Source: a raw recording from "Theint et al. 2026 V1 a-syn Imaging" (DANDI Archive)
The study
Thy1-jRGECO1a mice were injected in primary visual cortex (V1) with alpha-synuclein pre-formed fibrils, which seed aggregates, or a control solution, then imaged awake through a cranial window over the following months. It asks how cortical alpha-synuclein pathology affects spontaneous and visually evoked neuronal activity.

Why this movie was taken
It is one of many raw recordings across mice and months, not chosen for its content, and may be uneventful. The mouse is awake and head-fixed, 1 month after injection; which injection it got is not stated. Two-photon imaging of upper-layer V1. Left: jRGECO1a fluorescence, a red calcium indicator that brightens in neurons and their processes when they fire; it does not report aggregates. Right: same field, dF/F against each pixel's 30th percentile in the clip, black 0% to white +67%; faint flickering grain is photon noise. By protocol, gratings in one of 8 directions were shown to the opposite eye for 1 s, with 3 s gray between; onsets and directions are not in the file. 150 frames, 0 to 59.6 s, 0.4 s apart, each averaging 4 raw frames; 1.1 µm pixels. Frames were rigidly aligned and smoothed; motion in depth remains, bleaching is uncorrected, and the view may be rotated or mirrored.

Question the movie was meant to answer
Which neurons or processes, if any, change in fluorescence during grating presentation, where and when?

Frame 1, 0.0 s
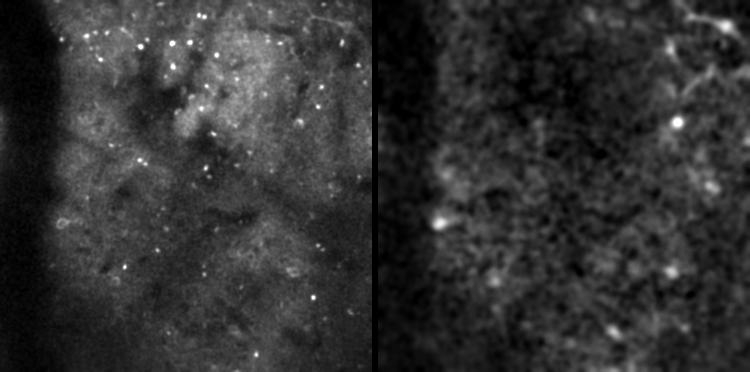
This is superficial visual cortex in an awake mouse, where Thy1-driven jRGECO1a labels mainly excitatory neurons. When such a neuron spikes, calcium enters through voltage-gated channels and the indicator brightens within a fraction of a second. It then dims quickly: in other Thy1-jRGECO1a mice, V1 responses halve in about 0.11 to 0.18 s (PMC6181368), so a transient can be over within one or two frames here. In V1 generally, many neurons prefer particular grating directions, so a given stimulus should recruit only a subset, on top of activity tied to arousal and running. The experiment asks whether seeded alpha-synuclein alters this balance; aggregates themselves are invisible here.

The plane is mostly neuropil, a felt of fine dendrites and axons, with few clear cell bodies. Some somata appear as rings, as expected when the indicator is excluded from the nucleus. The compact puncta, bright at baseline but mostly quiet in dF/F, are probably indicator accumulated in lysosomes, which this reporter line is known for, or autofluorescent material. The unlabelled band along one edge is probably a large vessel or its shadow.

Activity is already widespread: neuropil calcium is roughly 15 to 18% above baseline in the lower field, beside the band and on the far side, and about half that in the upper field. Against it stand a ring-shaped soma beside the band, a few other soma-sized spots and thin branching processes in the opposite upper corner. Whether a grating is on cannot be told, and a single frame cannot separate rising from decaying calcium.

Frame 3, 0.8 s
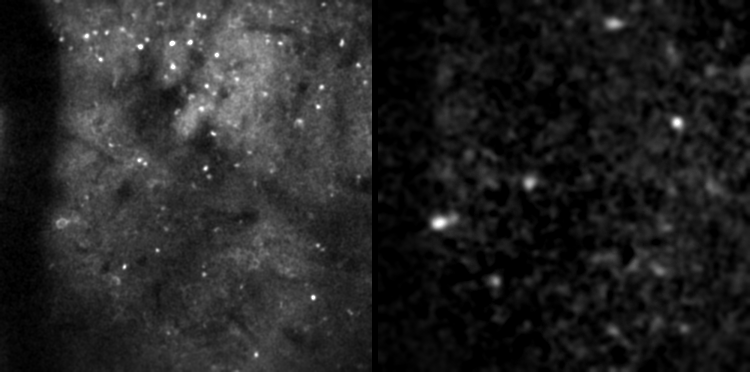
Activity here is becoming sparser: a general drop in neuropil calcium, from about 15% above baseline to 5% in the lower field, leaves a few local sources standing out. The branching processes in the far corner lose most of their signal within 0.4 s and are gone by 0.8 s. That is the pace expected of calcium being cleared after a brief burst in a dendrite or axon, given this reporter line's half-decay of under 0.2 s (PMC6181368). Tissue moving in depth is a poor explanation, because the calcium-insensitive puncta, including those in the same corner, keep their brightness to within several percent.

The ring-shaped soma beside the unlabelled band stays bright along with a short adjoining process. Holding its signal over 0.8 s suggests the neuron is still firing. A compact source in mid-field appears at 0.4 s and persists, and another strengthens near the top edge; these are probably newly active cells or dendrites cut in cross-section. One in the lower field peaks at 0.4 s, then falls. The overall decline with a few cells outlasting it could be the tail of a population response that began before the clip, but its onset was not seen.

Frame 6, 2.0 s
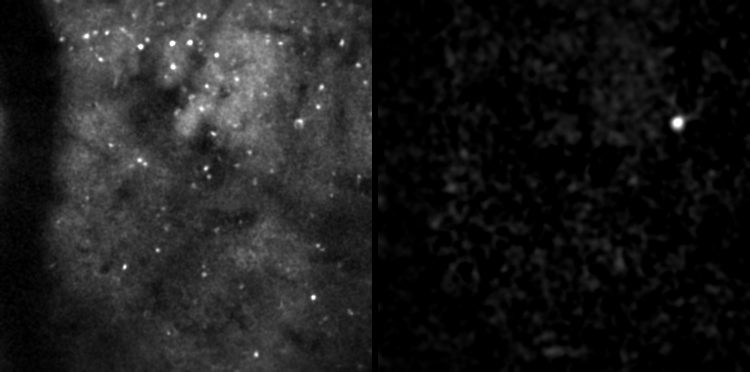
Activity across the field falls almost silent, and one compact structure below the far corner then stands out alone. This is probably a small soma or thick dendrite. Already bright at 0.8 s, it is almost lost at 1.2 s and undetectable at 1.6 s, then returns brighter at 2.0 s, at about 76% above baseline, with faint thin processes leaving it. Two bursts of firing would produce this, each admitting calcium into the body and its branches. Such quick loss is ordinary for jRGECO1a in this kind of mouse. The branching processes of the far corner reappear as it fades, and are gone again by 1.6 s. Nearby calcium-insensitive puncta hold steady throughout, so this exchange is better read as two structures active at different moments than as tissue shifting in and out of focus.

The ring-shaped soma is weaker at 1.2 s and then loses its outline in the raw image, as a neuron that has stopped firing would. With one source dominating and no neuropil rise alongside it, this burst is probably spontaneous rather than part of a grating response.

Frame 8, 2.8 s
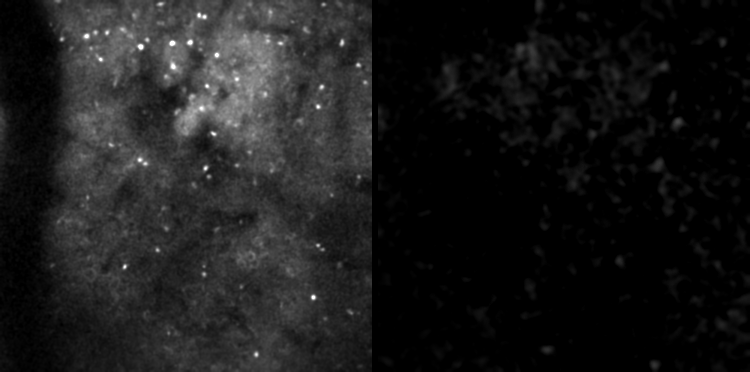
The compact soma or thick dendrite below the far corner is clearing calcium after its burst. Its signal steps down from about 76% above baseline at 2.0 s to 48% at 2.4 s and a trace at 2.8 s, while the thin processes leaving it fade first. A single brief burst would halve faster than this in such mice, so some firing probably continued into the first part of the decline. Thin processes, with more membrane per volume, usually clear faster. Steady puncta argue against drift in depth.

Ring-shaped cells in the lower field become slightly easier to see in the raw image as the neuropil around them dims, but they show no matching dF/F rise, so they are visible without being detectably active. The lower neuropil has sunk about 4% below its reference level, out of the display's range, while the upper field changes less and keeps a weak, patchy signal. No new group of cells switches on together, so this is a quiet phase, probably gray screen.

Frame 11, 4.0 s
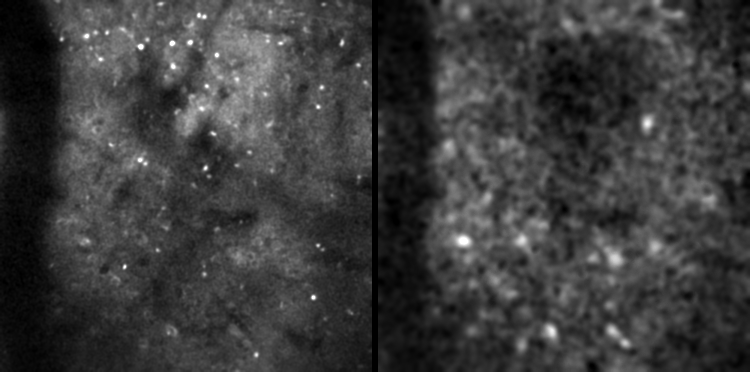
The neuropil brightens across the field by 4.0 s, by about 21 to 24% in the lower field and beside the unlabelled band, and several soma-sized sources stand out with it, the brightest close to the band. This is the first population rise whose onset is seen: many dendrites and axons would take up calcium together if a grating, or a change in arousal or running, drove the local network.

The build-up has two steps. At 3.2 s neuropil rises by some 8 to 14%, together with a thin process in the upper field, the far-corner process and one lower soma; this falls back at 3.6 s, and then the wider and larger rise comes within 0.4 s. The lower soma follows the same course, bright, nearly lost and bright again, and its ring stands out in the raw image in step because the cell itself is brightening. The upper neuropil patch that held the last signal at 2.8 s also rises, by about 11%, but is now the least elevated. Bright puncta do not change, so depth movement cannot account for a rise of this size. A short spontaneous or arousal-linked event followed by a grating response would fit, though one cycle cannot establish it.

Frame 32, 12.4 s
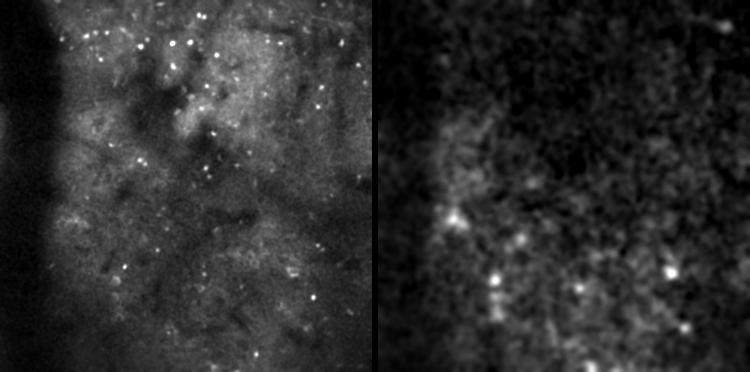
Activity in the local network is now recurring as brief episodes separated by near silence. The first ends by 5.2 s, one lower soma outlasting the neuropil at 4.8 s. Neuropil then builds slowly from about 6 s to a second peak at 8.0 to 8.4 s, where a compact body beside two bright mid-field puncta is the strongest source, about 80% above baseline. The field is nearly quiet from 9.2 to 10.8 s, and a third rise starts at 11.6 s and reaches about 23% at 12.0 s. By 12.4 s the diffuse signal is fading while several lower somata and a source beside the band stay bright, probably because calcium remains high in strongly driven cells.

The episodes peak near 4, 8.4 and 12 s, spaced close to the 4 s grating cycle, and the brightest sources differ each time, as expected if different directions recruit different neurons. This strengthens the case for grating-evoked firing, although three episodes without onset times cannot prove it.

Depth movement is an unlikely rival: calcium-insensitive puncta stay within a few percent through all three episodes. The rings and the far-corner process that grow clearer in the raw image at 12.0 s do so because they hold more calcium.

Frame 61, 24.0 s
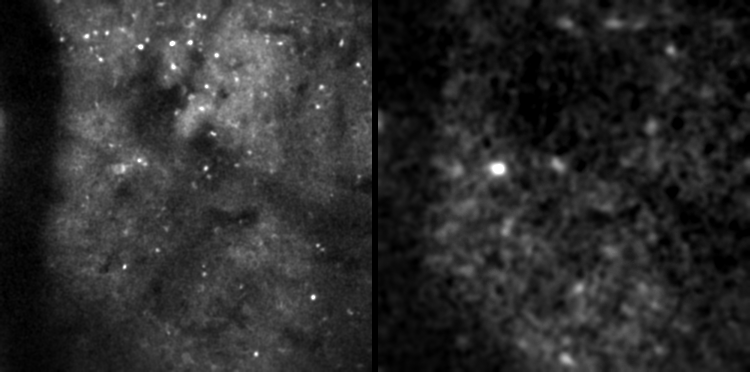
The local network is still alternating between widespread calcium elevation and near silence, with further episodes at 16, 20 and 24 s. With those near 4, 8.4 and 12 s, none is missing from the 4 s grating cycle so far, so a response locked to the stimulus is now the best explanation, though onsets remain unknown.

Different structures lead each time. At 16.0 s it is the compact body below the far corner, which doubles its brightness, with the far-corner process and a lower soma. At 20.0 s lower-field somata and an elongated process, probably a dendrite, stand out over the strongest neuropil rise. At 24.0 s the leader is the compact body beside two mid-field puncta, absent at 23.6 s. It is the same structure that led at 8.4 s, four cycles earlier, so this is probably a neuron selective for certain gratings. If directions were stepped in order, four steps would be the opposite direction of the same orientation.

Not everything follows the cycle. A lower-field soma fires alone at 17.6 s, and neuropil jumps by about 10% at 22.8 s with a few somata, then dips before the 24 s rise; these are probably spontaneous or arousal-linked. Signal falls away between 20.4 and 20.8 s, a normal pace for jRGECO1a in this kind of mouse, and puncta stay steady, so no depth shift is needed. At 22.0 s faint signal survives in the upper neuropil because it dips less than the lower field.

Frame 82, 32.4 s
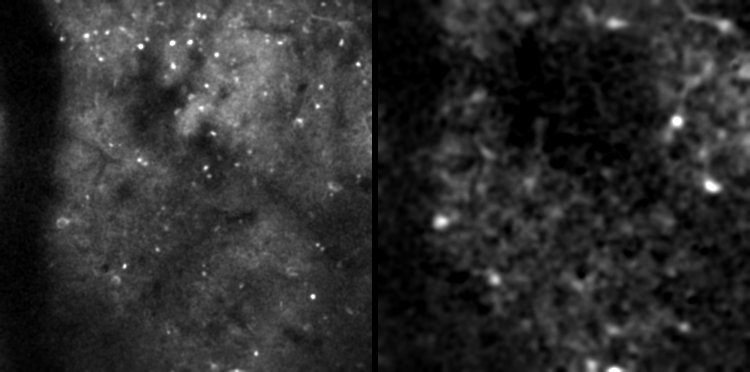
The local network goes through two more bouts, peaking at 28.0 and 32.0 s, with the field mostly quiet from 29.2 to 31.2 s apart from a faint neuropil rise at 30.0 s. Both fit the 4 s grating cycle. The cells involved overlap only partly: one lower-field soma and the compact body below the far corner are bright in both, a cluster of lower-field sources only in the first, and the soma beside the unlabelled band only in the second. Differently tuned neurons would produce this mix.

By 32.4 s the diffuse neuropil signal is weakening, while two compact sources on the far side strengthen, one at the end of a thin process. They are probably somata or thick dendrites still taking up calcium.

The pattern at 32.0 s repeats the one at 0.0 s closely: the band-side soma, the far-corner branches and the compact body below them are all active again, and the two maps correlate at about 0.6, where bouts in general share only about 0.2. Eight directions at 4 s each take 32 s, so the same direction probably came round again in a fixed order and drove the same neurons. A return to the same depth does not explain it, because steady puncta show that the plane had barely moved in between; the rings look sharper because those cells are brighter.

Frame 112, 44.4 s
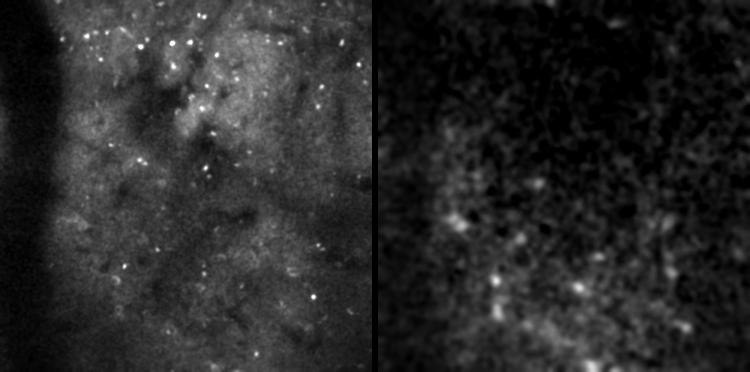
The local network goes through three further bouts, peaking at 36.0, 40.0 and 44.0 s, each on the 4 s grating cycle, with troughs near 33.6, 37.2 and 41.2 to 41.6 s. Each resembles the bout 32 s before it, at 4, 8 and 12 s, far more than it resembles bouts in general, as it should if eight directions are repeating in a fixed order and each drives its own set of neurons.

At 36.0 s the rise is confined mostly to the lower field, with many small somata in it. Around 34.4 to 34.8 s, between bouts, upper neuropil and a thin upright process are weakly active while the lower field sits below baseline. At 40.0 to 40.8 s the compact body beside two mid-field puncta leads and outlasts the neuropil, with a bent lower-field process, probably a dendrite. The same body led at 8.4 and 24.0 s, so this neuron has responded every 16 s. A different mid-field source peaks at 42.4 s and is nearly gone by 42.8 s, with only a weak neuropil rise of about 5%; this could be spontaneous firing between gratings.

At 44.0 s the neuropil brightens broadly, most strongly in the lower field, and by 44.4 s several lower somata outlast it, as strongly driven cells would. The far-corner process loses its signal within that 0.4 s, as calcium clears. The active source near the unlabelled band lies beside, not on, the ring-shaped soma of 32.4 s, so it is probably another cell or a process. Puncta change by no more than several percent.

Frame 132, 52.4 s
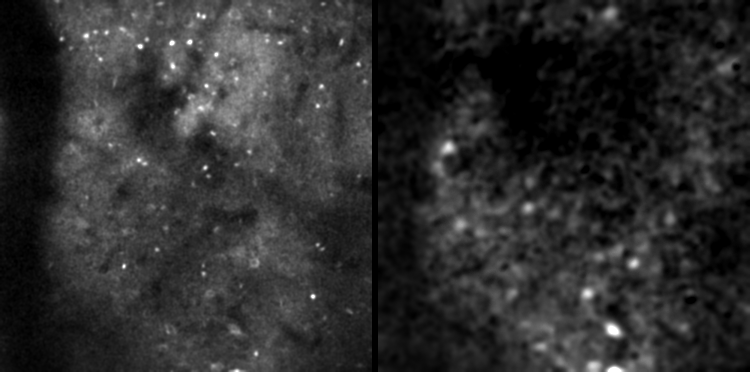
The local network passes through two more bouts, at 48.0 to 48.4 s and 52.0 to 52.4 s, with near silence at 49.2 to 49.6 s. Both again fit the 4 s grating cycle, and their leading cells differ: a cluster of somata below mid-field, the compact body below the far corner and an elongated process, probably a dendrite, in the first; bodies at the lower edge in the second. Both sets had led together before, at 16 and 20 s, one full set of eight directions earlier. Differently tuned neurons recruited in a repeating order would produce this.

Neuropil calcium builds beside the unlabelled band at 51.2 s, spreads through the lower field by 52.0 s, and more compact sources, including one beside the band, join by 52.4 s. Two bright puncta show no rise amid this neuropil, which fits calcium-insensitive material and argues against a uniform brightness change.

Most neuropil signal and the far-side body fall away between 48.4 and 48.8 s, a normal pace for jRGECO1a in this kind of mouse, although one soma fades more slowly, probably because it fired longer. At 52.4 s the plane may begin to shift: the puncta dim by some 8% for the first time, and part of the upper neuropil stays at or below baseline.

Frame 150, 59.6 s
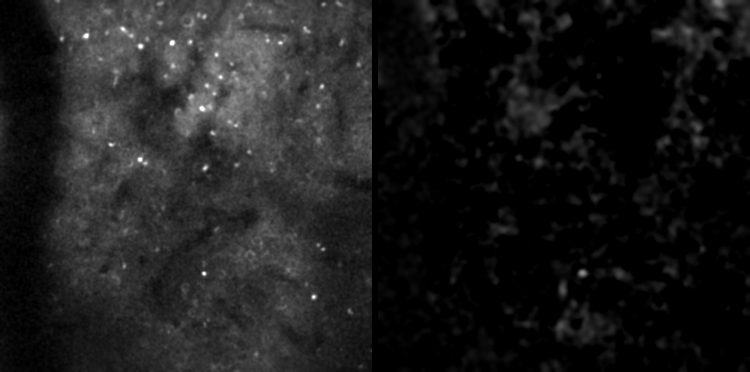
The local network completes another bout at 56.0 s, again on the 4 s grating cycle, while the tissue shifts in depth. From about 54 s most calcium-insensitive puncta lose roughly a third of their brightness and a few gain, so the plane no longer holds quite the same structures, and raw brightness falls in the upper field.

A soma near the unlabelled band fires between bouts, about 70% above baseline at 54.4 to 54.8 s, drops out at 55.2 s, returns at 55.6 s amid nearly silent neuropil, and reaches about 140% at 56.0 s. Its dim outline is still visible at 55.2 s, so the gap probably reflects a pause in firing rather than loss of focus. By 56.0 s it leads a broad rise with several other lower-field sources, then fades to a trace by 57.6 s. The body beside two mid-field puncta, which led at 8.4, 24.0 and 40.8 s, is bright again at 56.0 to 56.4 s: a fourth response at 16 s spacing, as an orientation-tuned neuron could give to opposite directions.

One lower-field body is active at 57.2 s and gone by 58.0 s; a second lingers from 57.6 to 59.2 s. A neighbouring spot coincides with a bright punctum, so it is more likely calcium-insensitive material shifting in focus than a firing cell. The upper patch that reappears in this quiet phase probably also reflects the shift. At 59.6 s weak, patchy neuropil signal is returning, but the clip ends before another bout can be confirmed. Recurring grating responses in changing subsets of neurons are the best reading, though without onset times.

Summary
In awake mouse V1, neurons that spike admit calcium, jRGECO1a brightens, and the signal falls as calcium is cleared. Here widespread neuropil and a sparse set of probable somata and dendrites were elevated at 0.0 s, then fell nearly silent by 2.4 to 2.8 s. Broad rises then peaked at or within 0.4 s of every multiple of 4 s from 4 to 56 s, fourteen without a gap, each about 1 s long. Neuropil rose by roughly 13 to 25% in the lower field and beside the unlabelled band, and by less in the upper field.

Neuropil rose together, reflecting many axons and dendrites, while the leading compact sources changed between bouts, as differently tuned neurons would. Several outlasted the neuropil, probably because they fired longer. Signals often vanished within 0.4 to 0.8 s, as expected where V1 responses of Thy1-jRGECO1a mice halve in 0.11 to 0.18 s (PMC6181368). Bright puncta, probably indicator held in lysosomes (PMC4846379), kept their brightness to within several percent until 52 s and did not follow the rhythm, so depth movement is not what made the bouts. From about 52.4 s the puncta dim, by roughly a third after 54 s, and a real depth shift affects the last bout. The display clips decreases below baseline, so "silent" means undetected.

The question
The movie answers this largely. Neuropil, especially in the lower field and beside the unlabelled band, and changing subsets of soma-sized sources brighten every 4 s, matching the grating cycle. The clearest frames are 4.0, 12.0 to 12.4, 16.0, 20.0, 28.0, 32.0, 36.0, 44.0, 48.0 and 56.0 s; 2.8, 33.6, 45.6 and 49.6 s show quiet phases. Bouts 32 s apart, one full set of eight directions, recruit nearly the same cells: their maps correlate at 0.45 to 0.64 before the final shift, against about 0.2 for other pairs. This makes grating-evoked firing, with directions in a fixed order, much the best explanation. Without onset times and directions, grating periods and preferred directions still cannot be assigned, and arousal or running evoked by each grating could add to the shared neuropil rise. Some events fall off the cycle, such as 3.2, 17.6, 22.8, 42.4 and 54.4 s, and are probably spontaneous. One clip from an animal of unstated treatment says nothing about alpha-synuclein's effect.

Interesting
1. The active constellation repeats after 32 s for the pairs 0 and 32, 4 and 36, 8 and 40, 12 and 44, 16 and 48, and 20 and 52 s. The 24 and 56 s pair matches less well, as expected once the plane has shifted. A clip of the same mouse two months later shows the same 32 s repeat. Confidence is high in the repeat, and moderate to high that it reflects stimulus tuning. Test with stimulus logs and many repeats.

2. The body beside two mid-field puncta responds at 8.4, 24, 40 and 56 s, and the body below the far corner at 0, 16, 32 and 48 s and also 28 s. If directions step by 45 degrees, 16 s is the opposite direction, so these may be orientation-tuned neurons with little direction preference. Confidence is high in the timing, moderate in the cause. Test against the stimulus order.

3. The source beside the unlabelled band is bright at 54.4 to 54.8 s, between bouts, pauses, and returns from 55.6 s to lead the 56 s bout. This could be spontaneous firing in a visually driven cell. Its outline stays visible during the pause, but it appears in this strength only after the depth shift. Confidence is low to moderate. Test with faster, multi-plane imaging.

4. Upper neuropil looks relatively bright in quiet phases (2.8, 22.0 s) and weak during bouts. It rises in the same bouts but varies less, so the contrast comes mostly from the lower field dropping below baseline. Weaker visual drive there, or more calcium-insensitive fluorescence diluting the signal, could explain it. Confidence is moderate in the pattern, low in the cause. Test by mapping retinotopy and comparing with a calcium-independent label.

